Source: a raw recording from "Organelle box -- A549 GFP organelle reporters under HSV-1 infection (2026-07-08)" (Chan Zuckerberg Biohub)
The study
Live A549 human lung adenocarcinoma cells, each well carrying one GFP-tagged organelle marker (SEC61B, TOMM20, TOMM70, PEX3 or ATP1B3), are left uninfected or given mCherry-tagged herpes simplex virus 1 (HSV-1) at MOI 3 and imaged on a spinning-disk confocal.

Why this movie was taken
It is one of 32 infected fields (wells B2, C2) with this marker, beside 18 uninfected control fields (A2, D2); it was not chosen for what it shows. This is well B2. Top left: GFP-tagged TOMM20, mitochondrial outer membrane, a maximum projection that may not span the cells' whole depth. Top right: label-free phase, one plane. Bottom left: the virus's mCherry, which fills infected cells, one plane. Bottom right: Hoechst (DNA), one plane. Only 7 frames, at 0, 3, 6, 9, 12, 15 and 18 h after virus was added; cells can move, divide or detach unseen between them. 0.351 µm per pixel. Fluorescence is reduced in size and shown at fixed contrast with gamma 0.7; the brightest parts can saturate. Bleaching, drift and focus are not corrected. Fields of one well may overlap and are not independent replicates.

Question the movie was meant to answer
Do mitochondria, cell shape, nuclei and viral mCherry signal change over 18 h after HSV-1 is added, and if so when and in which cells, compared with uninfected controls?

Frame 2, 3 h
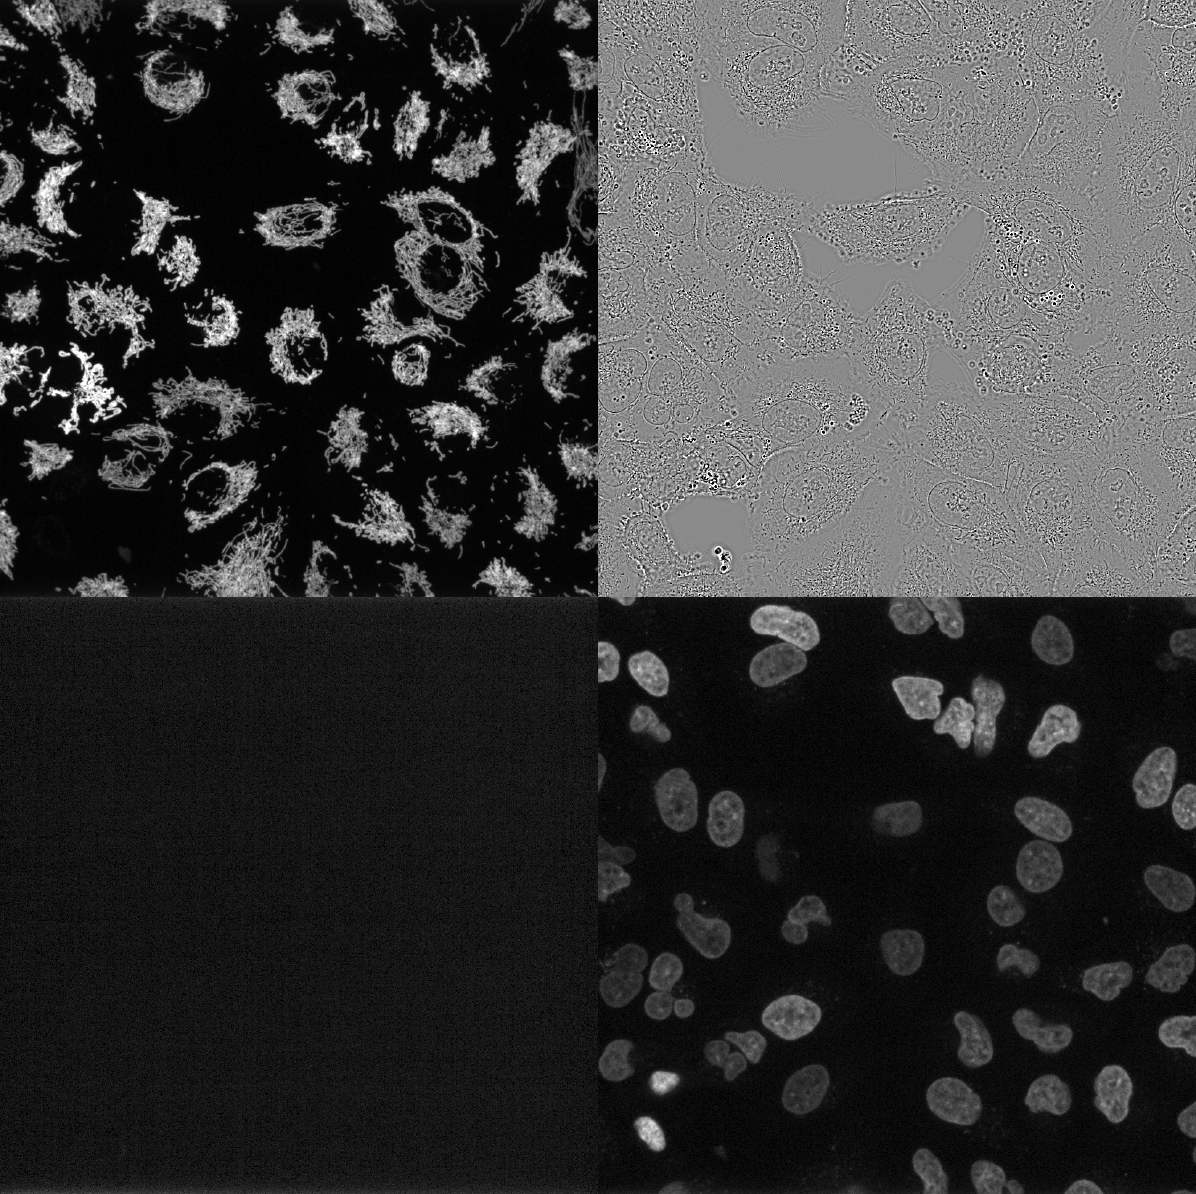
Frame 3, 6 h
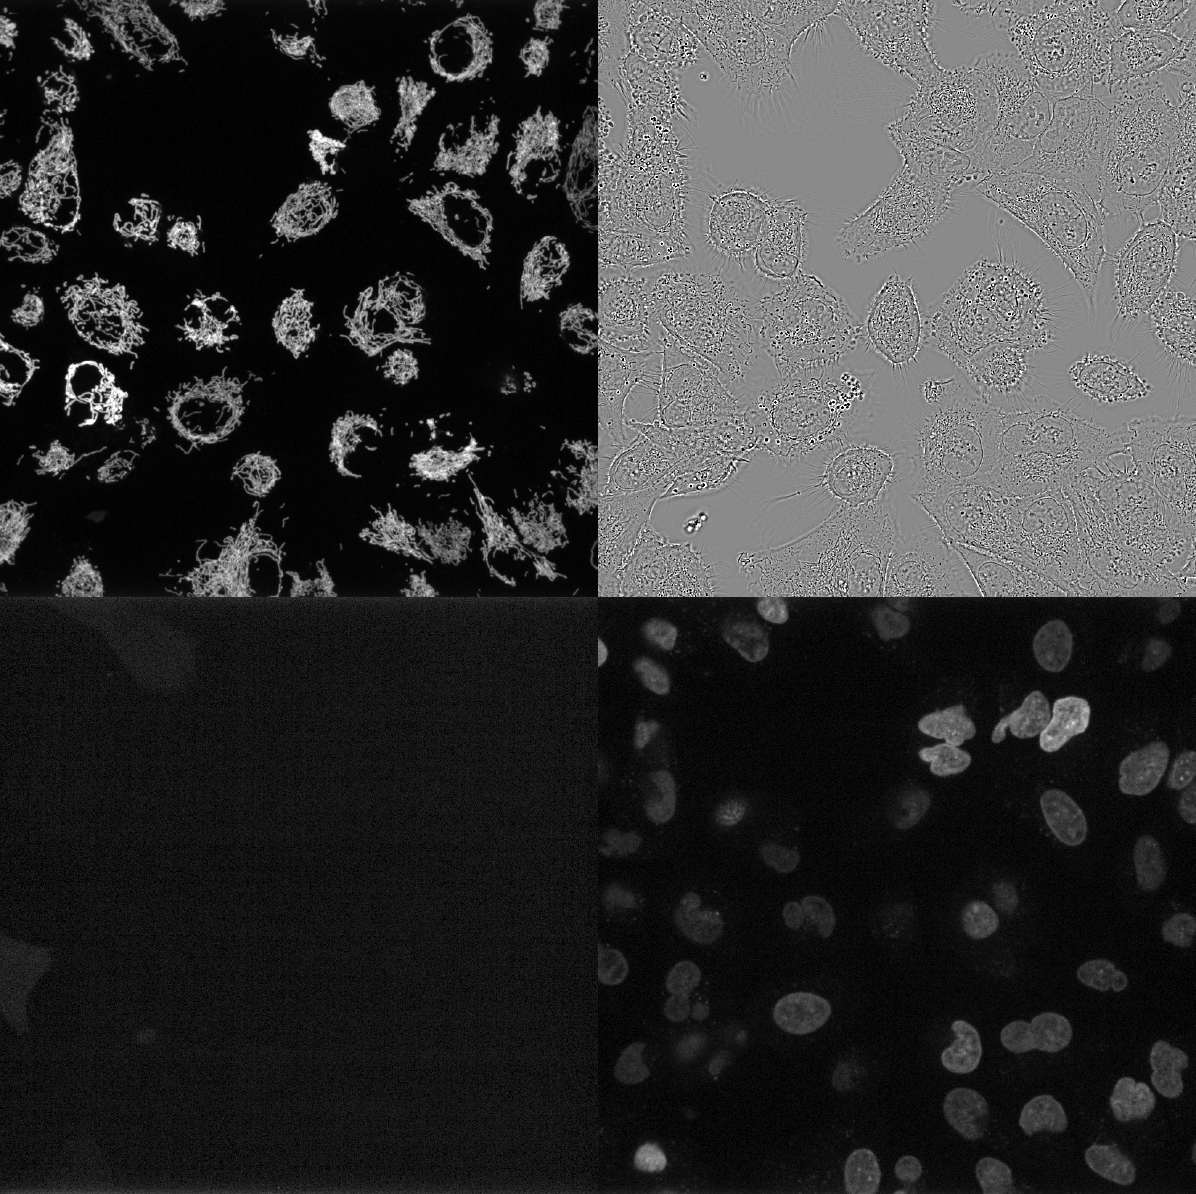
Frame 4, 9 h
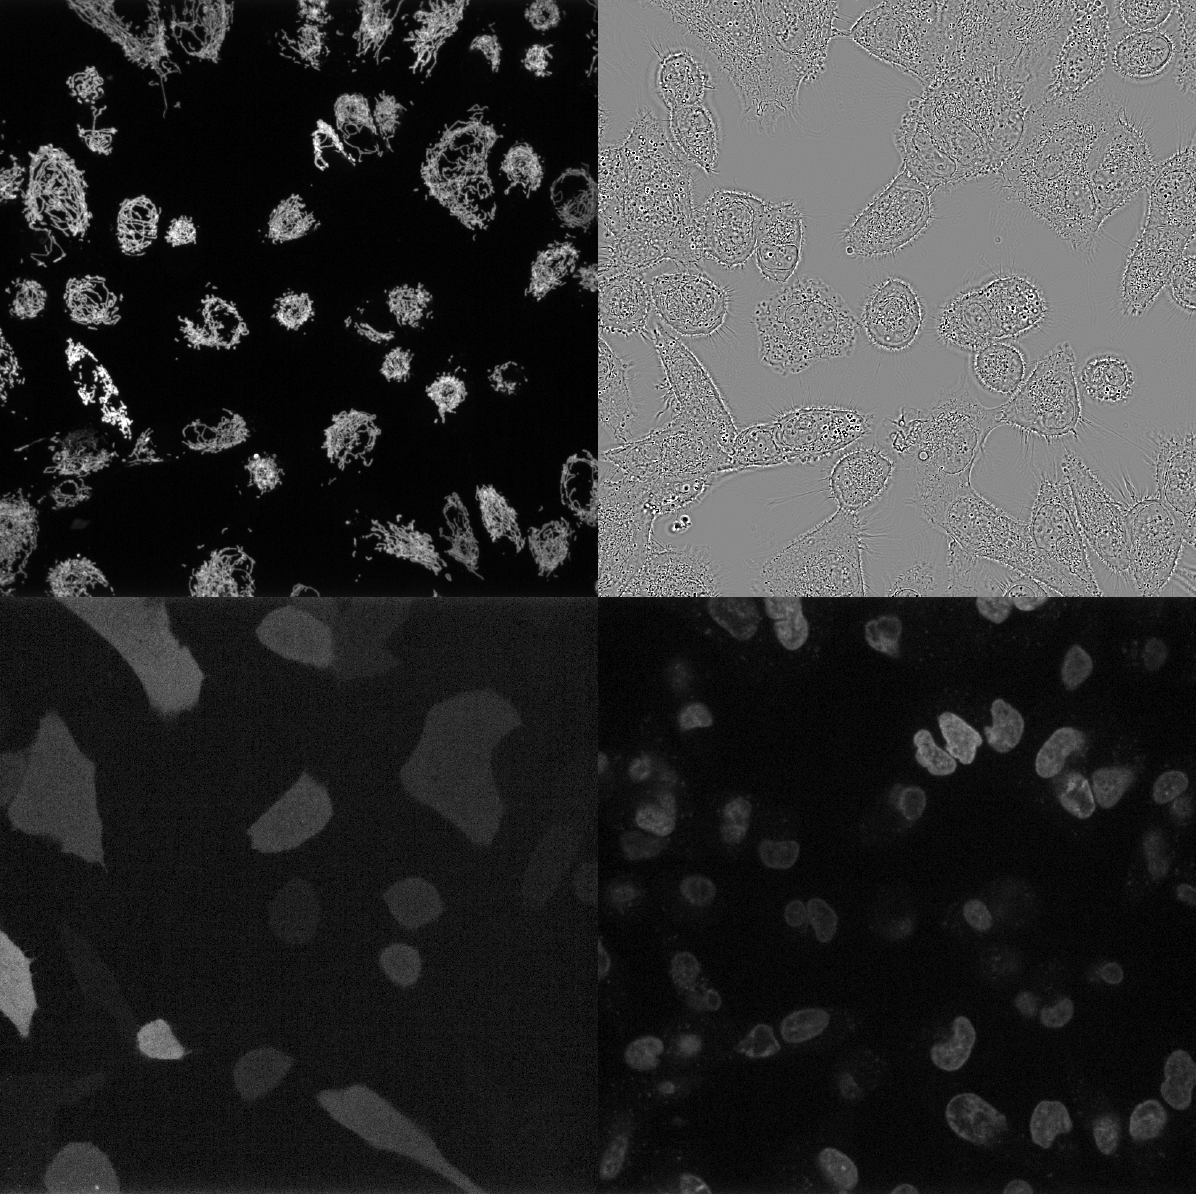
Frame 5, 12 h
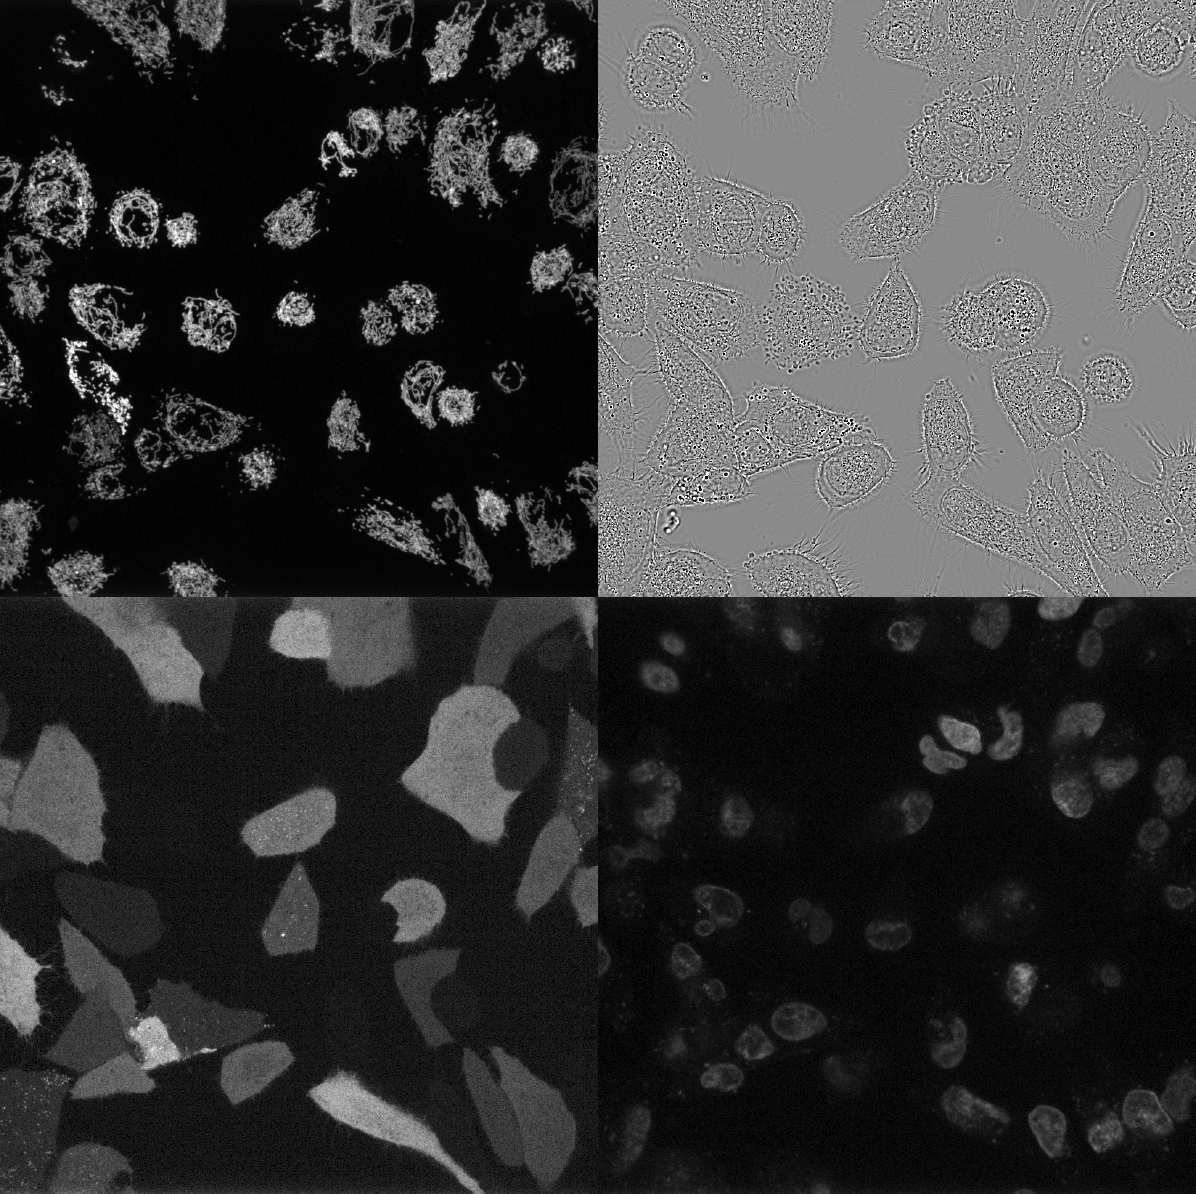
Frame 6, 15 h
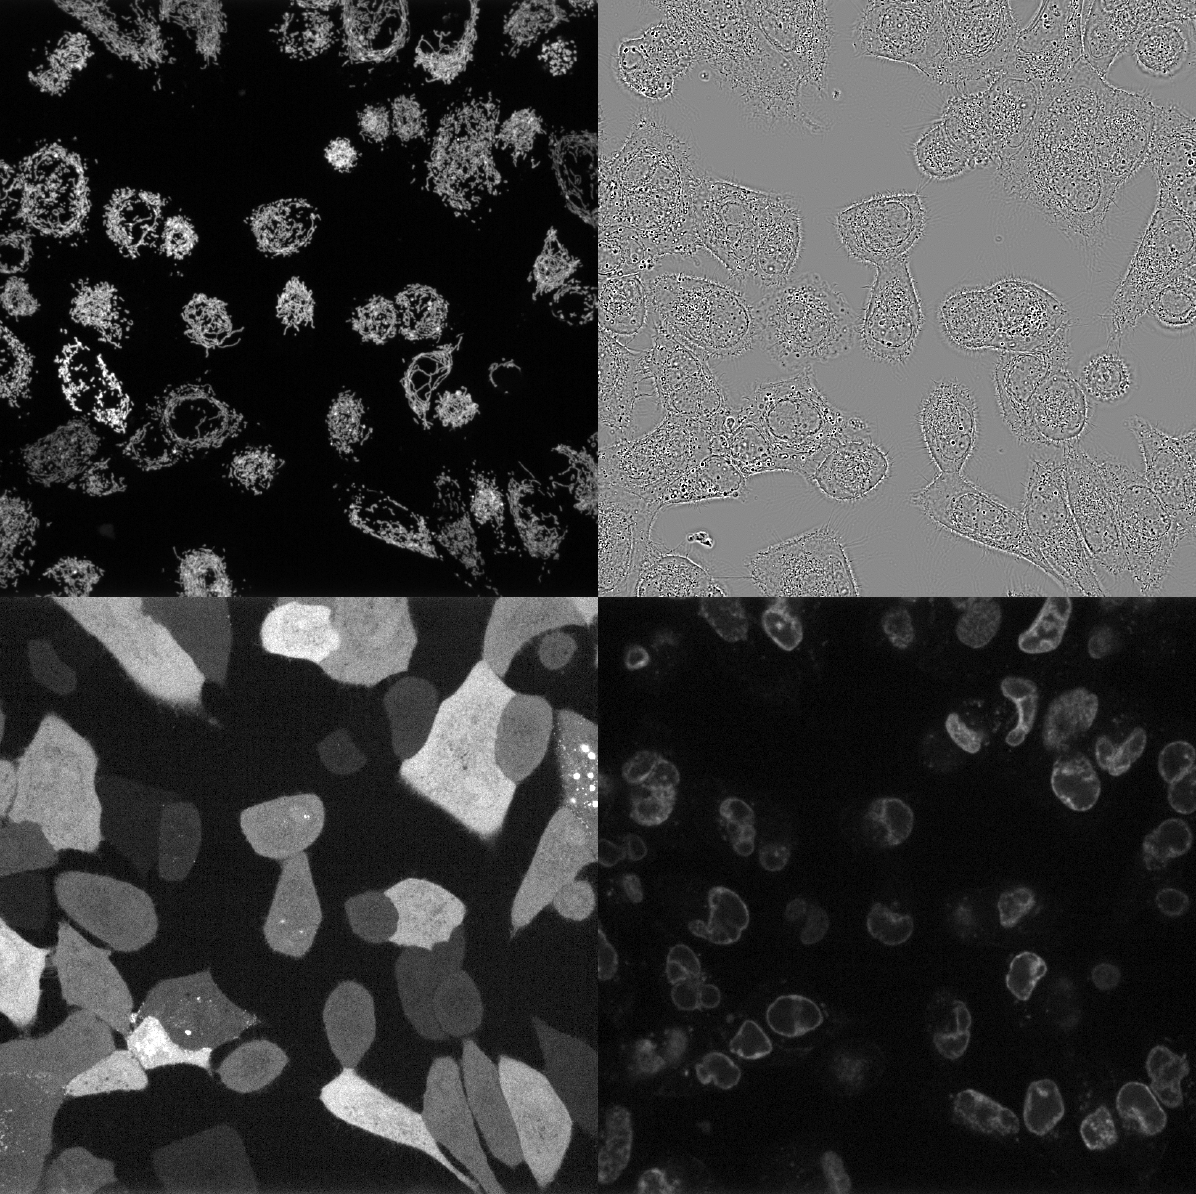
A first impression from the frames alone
Cells contract before detectable viral reporter, and some re-spread as reporter rises. Seen: between 3 and 6 h many cells without mCherry pull inward and leave fine radiating fibres, while the first positive cell at the upper gap stays spread. By 12-15 h several contracted cells, including the late pair, broaden just as their mCherry appears. Earlier notes record that uninfected sheets close their gaps over these hours. HSV-1 rounding is usually treated as a consequence of viral gene expression that accumulates with it. Here the first wave looks early, reversible and separable from reporter level. Inference: an entry-triggered signal, an immediate-early or tegument effect, an innate response or a component of the inoculum drives the first wave, and the cells then partly adapt.

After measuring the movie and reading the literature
Herpes-infected cells shrink before viral reporter shows
After herpes simplex virus is added, many lung cells pull in before the virus's red marker can be seen in them while uninfected cells keep closing their gaps; a few hand-picked cells spread again as the marker appears, but counting all trackable cells did not link the two.

Two parts of the finding must be separated. Contraction before visible reporter stands; re-spreading as reporter rises does not stand as a rule.

What speaks against comes first. Over all trackable cells in four infected fields, 17 of 74 intervals in which mCherry turned on showed growth above 20%, much as in intervals that stayed unlabelled (19 of 94) or in controls (31 of 197). Among cells starting small, 13 of 23 turning red grew, against 10 of 21 unlabelled and 14 of 34 controls. Infected fields never regain cover. Between 3 and 6 h, unlabelled infected cells did not shrink significantly more often than controls (19 of 64 against 7 of 37); the early loss is strong only in the main movie.

The contraction itself is clear by 9 h. The main field falls from 89% to 69% covered between 3 and 9 h, with 2% of covered area red at 6 h; three other infected fields lose cover and two controls gain it. From 6 to 9 h, 20 of 47 cells without detectable mCherry shrank by over 17%, against 7 of 43 controls (Fisher p=0.011). These are neighbouring cells in two wells per condition, so p values are indicative. In the late pair, cell A is contracted at 6 and 9 h with mCherry inside the control null, and is larger and red at 15 h. Such re-spreading examples exist, but were chosen by eye.

Could the data processing produce this? Phase is one plane and its edges are sharp, so the gaps are not a GFP-projection effect. mCherry is one plane with a black point and gamma, and can miss faint signal; thus 'unlabelled' means undetected. Three-hour sampling hides faster cycles. Nothing is averaged across cells in the movie.

Mechanism is untested. Absence of mCherry is not absence of viral protein. The delay, the stagger, and smaller red cells at 9 h in 3 of 4 fields with one tie favour an infection stage that leads the reporter. Entry, tegument, innate and handling causes remain open, since no mock inoculum or inactivated virus is documented.

The nearest opened paper, PMC6249643, reports HSV-1 cytopathic effect from 8-10 h in live HeLa cells and shrink-recover cycles for vaccinia. PMC5215335 shows a viral complex that holds adhesions against rounding, and PMC8500954 shows Rho-kinase-sensitive contractility. What is left as new is modest: the lead of contraction over this reporter in A549 cells at 6-9 h. It is a case of known HSV-1 rounding.

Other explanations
1. Entry signal, tegument or innate response without viral gene expression (reader's reading). For: contraction with mCherry inside the null (2 of 4 outlined cells at 6 h). Against: delay and stagger; red cells smaller in 3 of 4 fields at 9 h. Not excluded; about 0.15.
2. Inoculum component, temperature or well handling. For: no mock inoculum documented. Against: seen in both infected wells, neither control well, not near time 0. About 0.08.
3. Paracrine or mechanical pull from infected neighbours. For: some unlabelled cells round beside red ones, including one at 15-18 h. Against: almost no red area at 6 h in the main movie, though unlabelled infected neighbours could act. About 0.05.
4. Mitosis, focus or outline error. Against: contraction lasts several frames, edges and gaps are sharp, controls lack it. Outline error does add noise per cell. About 0.02.
For re-spreading, regression to the mean is a live rival: 14 of 34 small control cells also grew.

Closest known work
Nearest: PMC6249643 (opened). Label-free live imaging of HeLa cells with HSV-1-GFP (CMV promoter): cytopathic effect from 8-10 h, roughening at 16 h. Same: early live HSV-1 shape change. Differs: first infected time after 0 is 8 h and no per-cell area against reporter in the passages read. It also shows vaccinia shrink-recover cycles and cites Schramm 2006 (not opened) for vaccinia rounding early, flattening late.
PMC5215335 (opened): pUL7-pUL51 stabilises focal adhesions; deletion mutants round faster. Same: HSV-1 rounding and a counteracting viral factor. Differs: images described at 8 and 16 h in fixed cells, no tracked recovery.
PMC8500954 (opened): HSV-1 raises active RhoA and stress fibres in trabecular meshwork cells, reduced by a Rho-kinase inhibitor. Differs: cell type, no reporter timing.
PMC7326776 (not opened, abstract): live single-cell ICP4 kinetics; no shape data in the abstract.
Left as new: only the timing, A549 cells shrinking at 6-9 h while this reporter is still undetected.

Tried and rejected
Re-spreading with reporter onset as a population rule: rejected as unsupported (17 of 74 against 19 of 94 unlabelled and 31 of 197 control intervals; a first version gave 18 of 78, 20 of 96 and 51 of 230). Field-wide recovery: absent. Counting cells below the control 10th percentile failed because that cut (168 µm2) caught segmentation fragments, so fragments below 200 µm2 were dropped and paired ratios used. Area per nucleus made red cells smaller in 4 of 4 fields at 9 h; per-cell medians give 3 of 4 with one tie, which I use instead. Mean footprint per nucleus also fell in one control (1064 to 938 µm2) as density rose, so it is weak evidence. A search for faint reporter at 6 h by subtracting earlier frames revealed only a few extra cells. Automatic components could not isolate the central cell.

